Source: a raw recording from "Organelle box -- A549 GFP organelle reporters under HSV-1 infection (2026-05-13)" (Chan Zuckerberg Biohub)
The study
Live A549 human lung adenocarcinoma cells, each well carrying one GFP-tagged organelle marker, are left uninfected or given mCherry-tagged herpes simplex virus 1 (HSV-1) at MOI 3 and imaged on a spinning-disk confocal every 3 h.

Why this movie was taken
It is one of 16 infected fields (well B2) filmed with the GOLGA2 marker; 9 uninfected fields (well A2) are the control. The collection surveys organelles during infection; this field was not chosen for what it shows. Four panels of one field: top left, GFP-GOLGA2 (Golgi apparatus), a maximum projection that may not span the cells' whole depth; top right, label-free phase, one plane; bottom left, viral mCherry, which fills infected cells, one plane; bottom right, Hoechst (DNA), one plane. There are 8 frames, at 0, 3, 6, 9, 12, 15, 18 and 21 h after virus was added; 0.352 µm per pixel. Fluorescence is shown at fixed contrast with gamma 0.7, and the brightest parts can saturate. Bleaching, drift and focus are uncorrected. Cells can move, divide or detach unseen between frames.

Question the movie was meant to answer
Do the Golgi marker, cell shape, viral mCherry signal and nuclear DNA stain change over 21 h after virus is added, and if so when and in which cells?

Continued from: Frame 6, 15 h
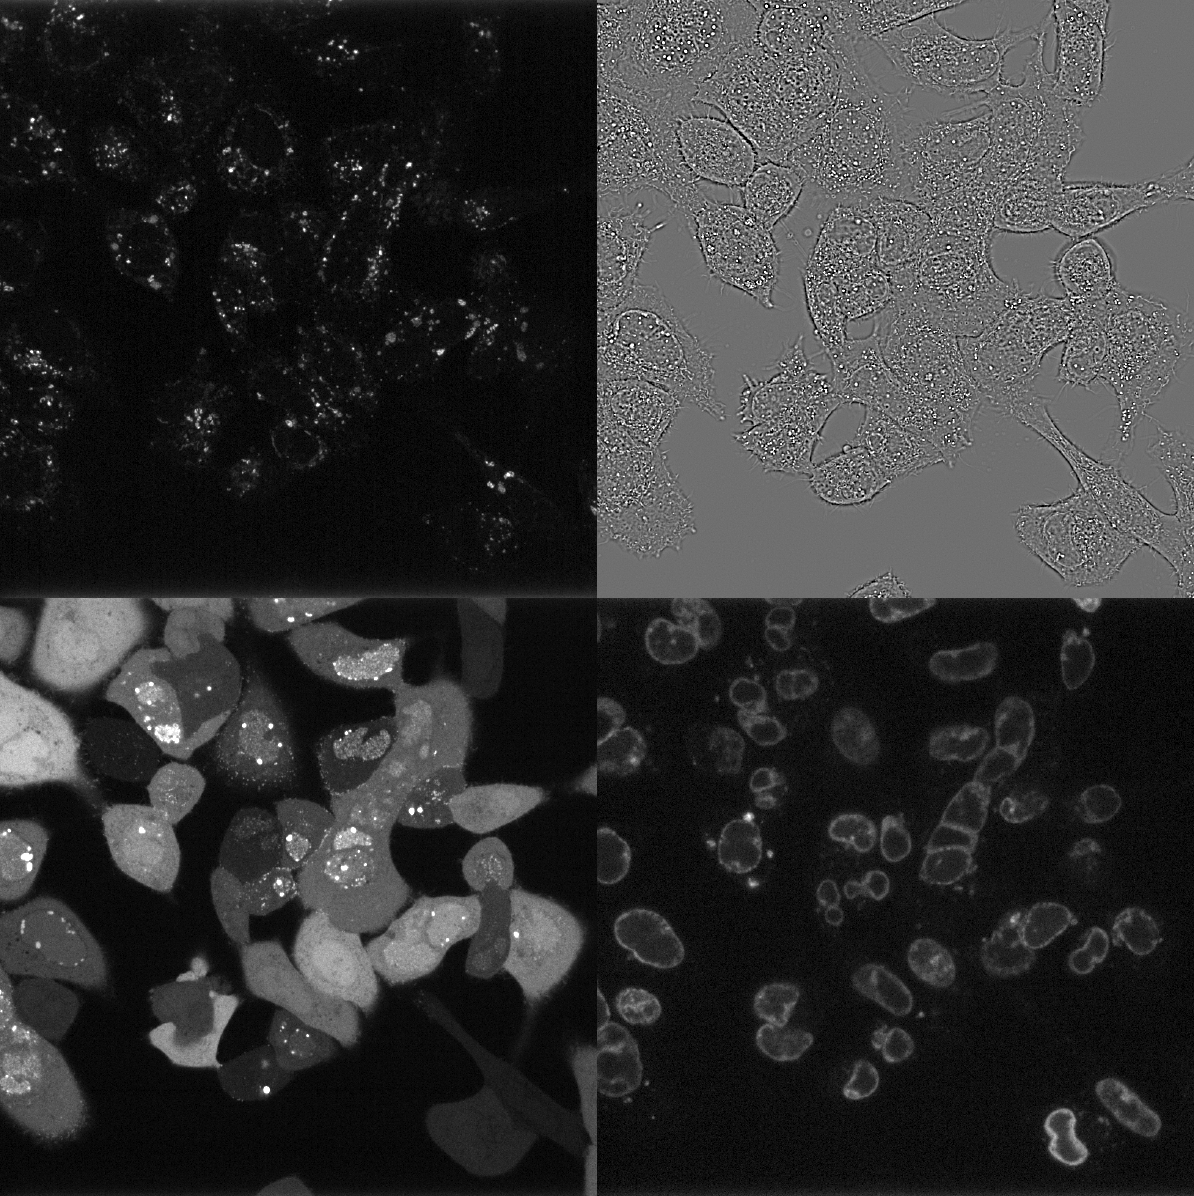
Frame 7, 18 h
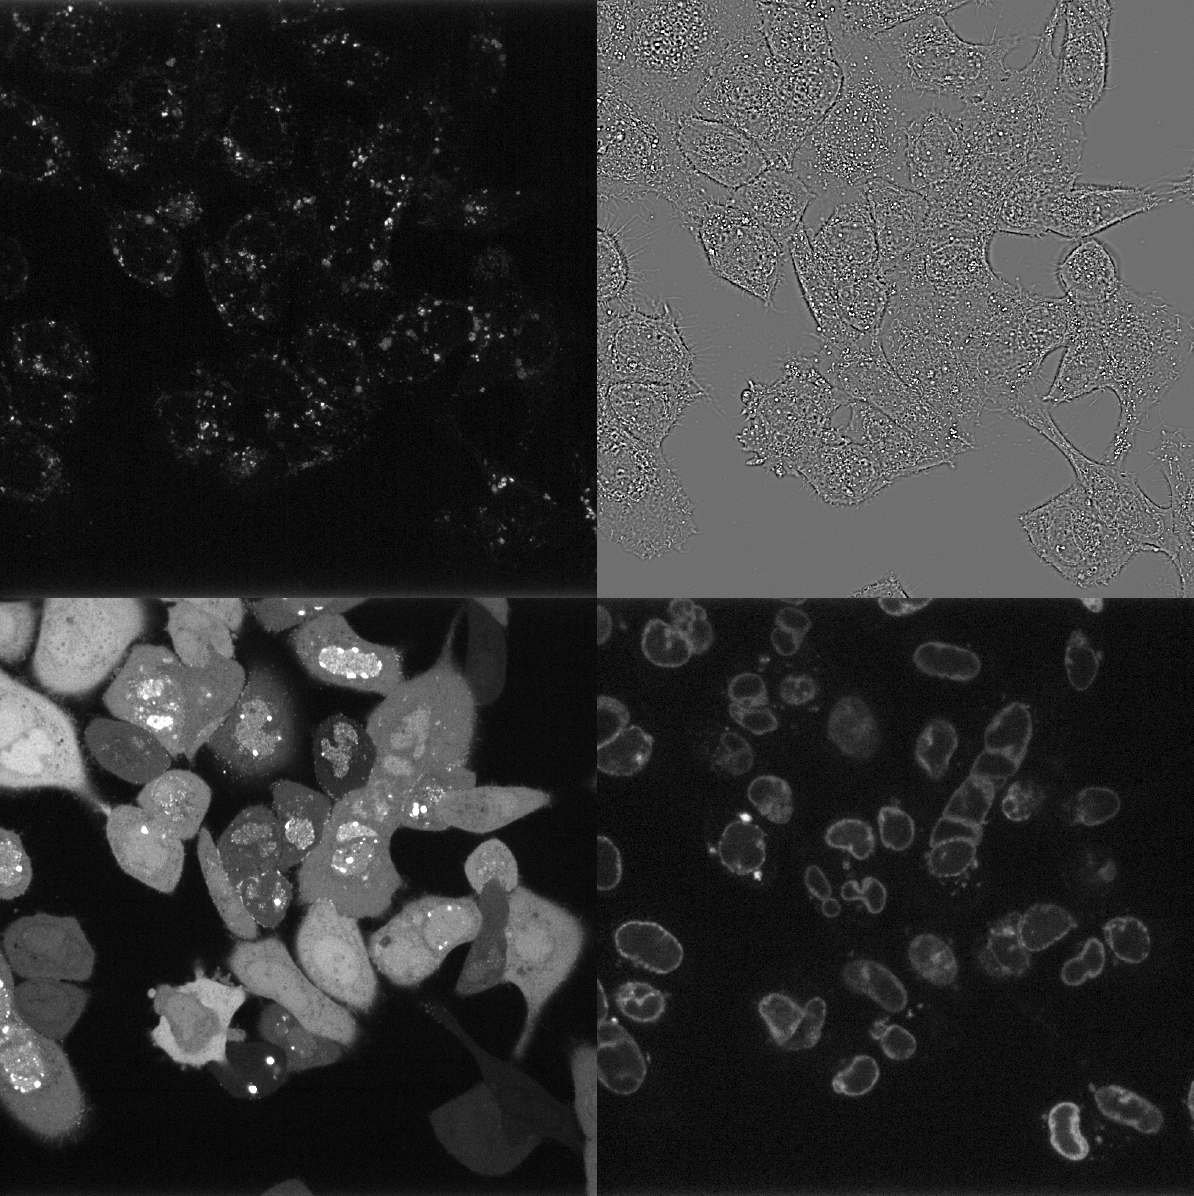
With every cell now infected, viral protein keeps building up in nuclei. The last barely positive cell in the upper sheet has gained moderate mCherry. In several neighbours, granular signal fills more of the nucleus, and one elongated nucleus has large spots along its rim, probably growing replication or assembly compartments.

Both earlier wrapped pairs are converging in brightness without yet mixing. In the upper pair, the enclosed cell has risen from under half to about three-quarters of its partner's level, but a step in mCherry still marks their border. In the lower pair, the inner cell has risen from about a third to some two-thirds and keeps a sharp outline, now almost fully ringed by its neighbour. Open cytoplasm should even out a diffusible protein quickly, so these pairs are probably still separate cells whose own expression is catching up. A cell beside the five-nucleus body has also come to match its brightness, a possible recruit, although overlap or matched expression would look the same.

GOLGA2 remains scattered with no sign of ribbon recovery. The cells are not visibly lysing: one small rounded cell has respread, and its lobed nucleus now looks larger and oval.

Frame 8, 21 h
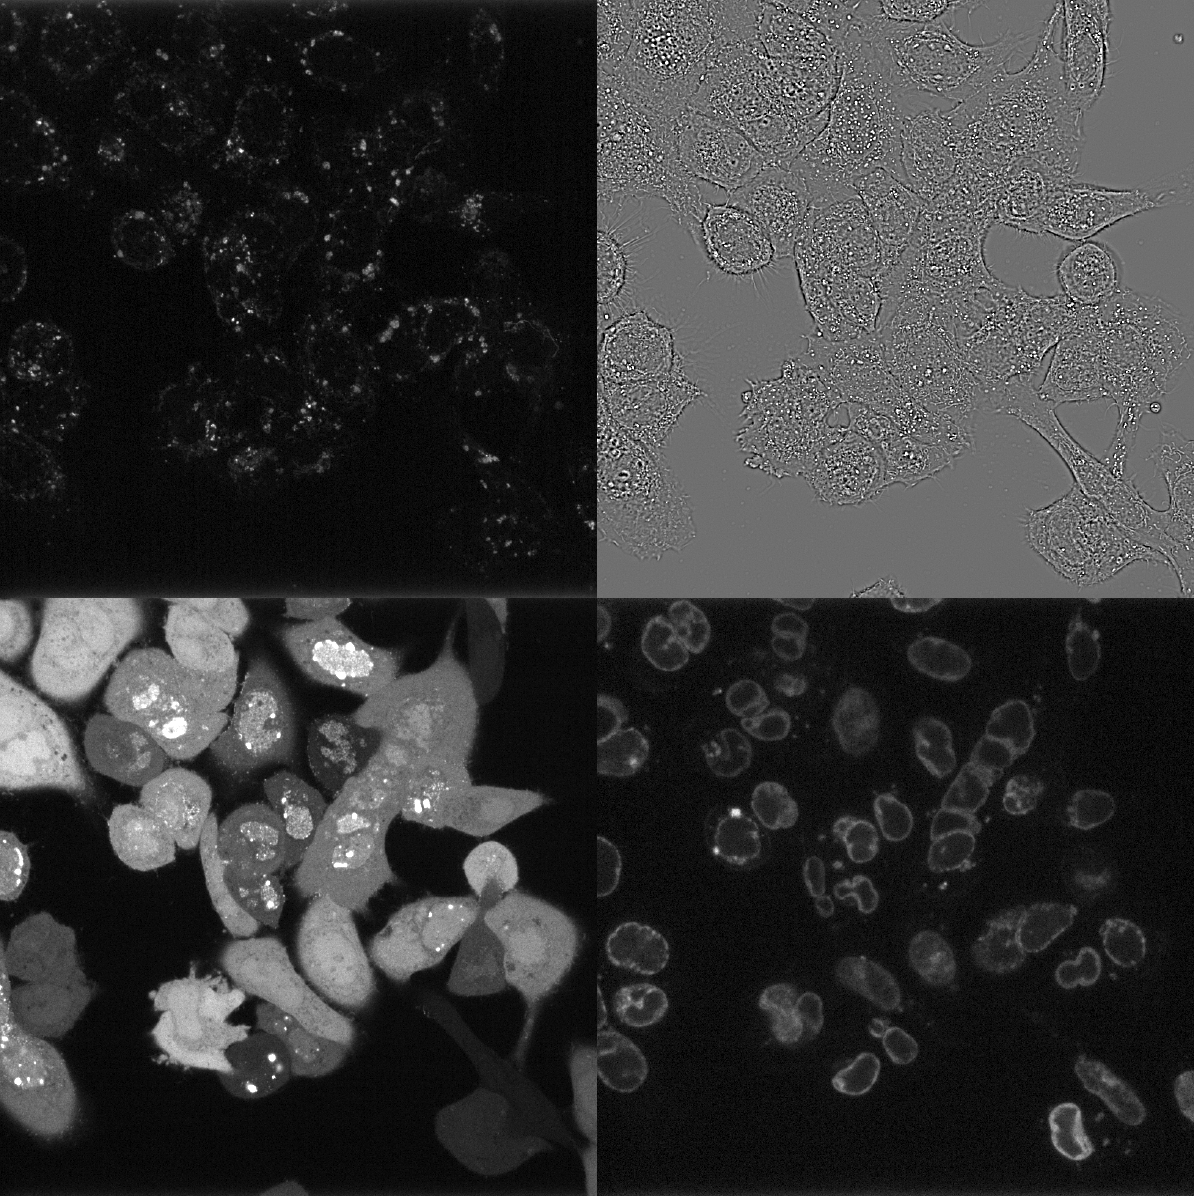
Viral protein keeps collecting in nuclei late in infection, and cell borders now give mixed evidence for fusion. In the upper wrapped pair, the enclosed cell's mCherry has reached its partner's level and their border is undetectable, favouring fusion since 18 h, although matched expression cannot be excluded. In the lower pair, both cells have brightened, but the inner cell's cytoplasm is still only about two-thirds as bright as its partner's, and sharp steps separate them along interlocking edges. Only the inner nucleus approaches the partner's level. Their contents are therefore probably still unmixed, after about 9 h of close wrapping. A dim, spot-filled cell touching this pair also stays distinct, and the five-nucleus body gains no clear recruit.

The late cell beside the upper pair now has granular nuclear mCherry, and the brightest spots over the elongated nucleus cover about twice the area they did at 18 h, consistent with growing replication or assembly compartments. Several nuclei keep Hoechst at their rims.

GOLGA2 remains scattered and generally dimmer, without ribbon recovery. Bleaching may add to the dimming, but uninfected fields still have large perinuclear Golgis at this time. One cell has rounded up on retraction fibres, gathering its fragments around the nucleus, but widespread lysis is not visible by 21 h.

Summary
A549 cells normally gather the GOLGA2-marked cis-Golgi into a ribbon beside the nucleus; HSV-1 replicates in the nucleus, and its later assembly uses host membranes. At 0 h most cells had a compact Golgi and no mCherry. Faint viral expression appeared in one or two cells by 3 h, over about 10 of 44 nuclei at 6 h, 30 of 45 at 9 h and 38 of 40 at 12 h, and over all by 15 h. The staggered onset probably reflects differing initial infections, with cell-to-cell spread possible.

As expression rose, the Golgi broke into coarse and then finer fragments, with no recovery by 21 h. Hoechst moved to nuclear rims from about 6 h, consistent with replication compartments displacing host chromatin, as known for HSV-1 (PMC6832731). Cells retracted and rounded at 6–9 h, but many later respread. From 12 h, granular mCherry built up over many nuclei. Some neighbours probably fused, including a body with about five nuclei by 12 h. Widespread lysis was not visible.

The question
Largely answered: all four features change, and two uninfected fields do not show these changes. mCherry begins at 3 h and is in every cell by 15 h; the uninfected fields stay dark. The typical bright GOLGA2 patch shrinks from about 38 µm² at 0 h to 28 at 6 h, 17 at 9 h, 7 at 12 h and 5 at 21 h, and a second infected field matches this; uninfected patches stay at about 36–59 µm², so bleaching is not the main cause. Hoechst rims are clear in several cells at 6 h and in about 40% of nuclei at 21 h, against under 10% in uninfected fields. Cell shape changes most by 6–9 h, including in cells without detectable mCherry, whereas uninfected cells stay spread, fill their gaps and divide; nuclei number about 40 throughout here.

Golgi breakup broadly tracks expression, but not strictly: one cell's Golgi opened before its mCherry was clear, and another kept a cluster under granular nuclear mCherry. The virus-treated well, not imaging alone, therefore goes with these changes. One well per condition and 3 h sampling still limit cause and order, especially for rounding.

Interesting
1. Infected cells probably fuse: outlines vanish, nuclei align in continuous mCherry, and two neighbours with compact Golgis are absorbed between 9 and 12 h. Yet one wrapped pair stays sharply divided to 21 h while another evens out, so contact is not enough. This could mean a fusogenic glycoprotein B variant, as in syncytial strains (PMC10892784), or selective contacts. Moderate confidence; overlap and matched expression remain possible. Membrane labelling, photobleaching across former borders, and glycoprotein B mutants would test it.

2. Viral mCherry distributes differently between cells. Some early, bright cells stay largely diffuse, while several later ones fill their nuclei with granules, and an elongated cell rimmed with Hoechst at 6 h stays dim through 21 h. Infection stage, viral dose or incomplete expression could explain this; so could the tag itself, since some tagged capsid proteins aggregate in nuclei (PMC3432071). The pattern is fairly certain in one plane, its meaning is not; identifying the tagged protein, z-stacks and ICP8 or capsid staining would help.

3. Retraction often reverses, and a blebbing cell respreads while its mCherry rises. Adhesion may be lost temporarily rather than through death. Respreading is clear, and its absence from uninfected fields points to the infection, but not to which step; faster imaging, mock-treated wells, and viability and focal-adhesion reporters would test it.

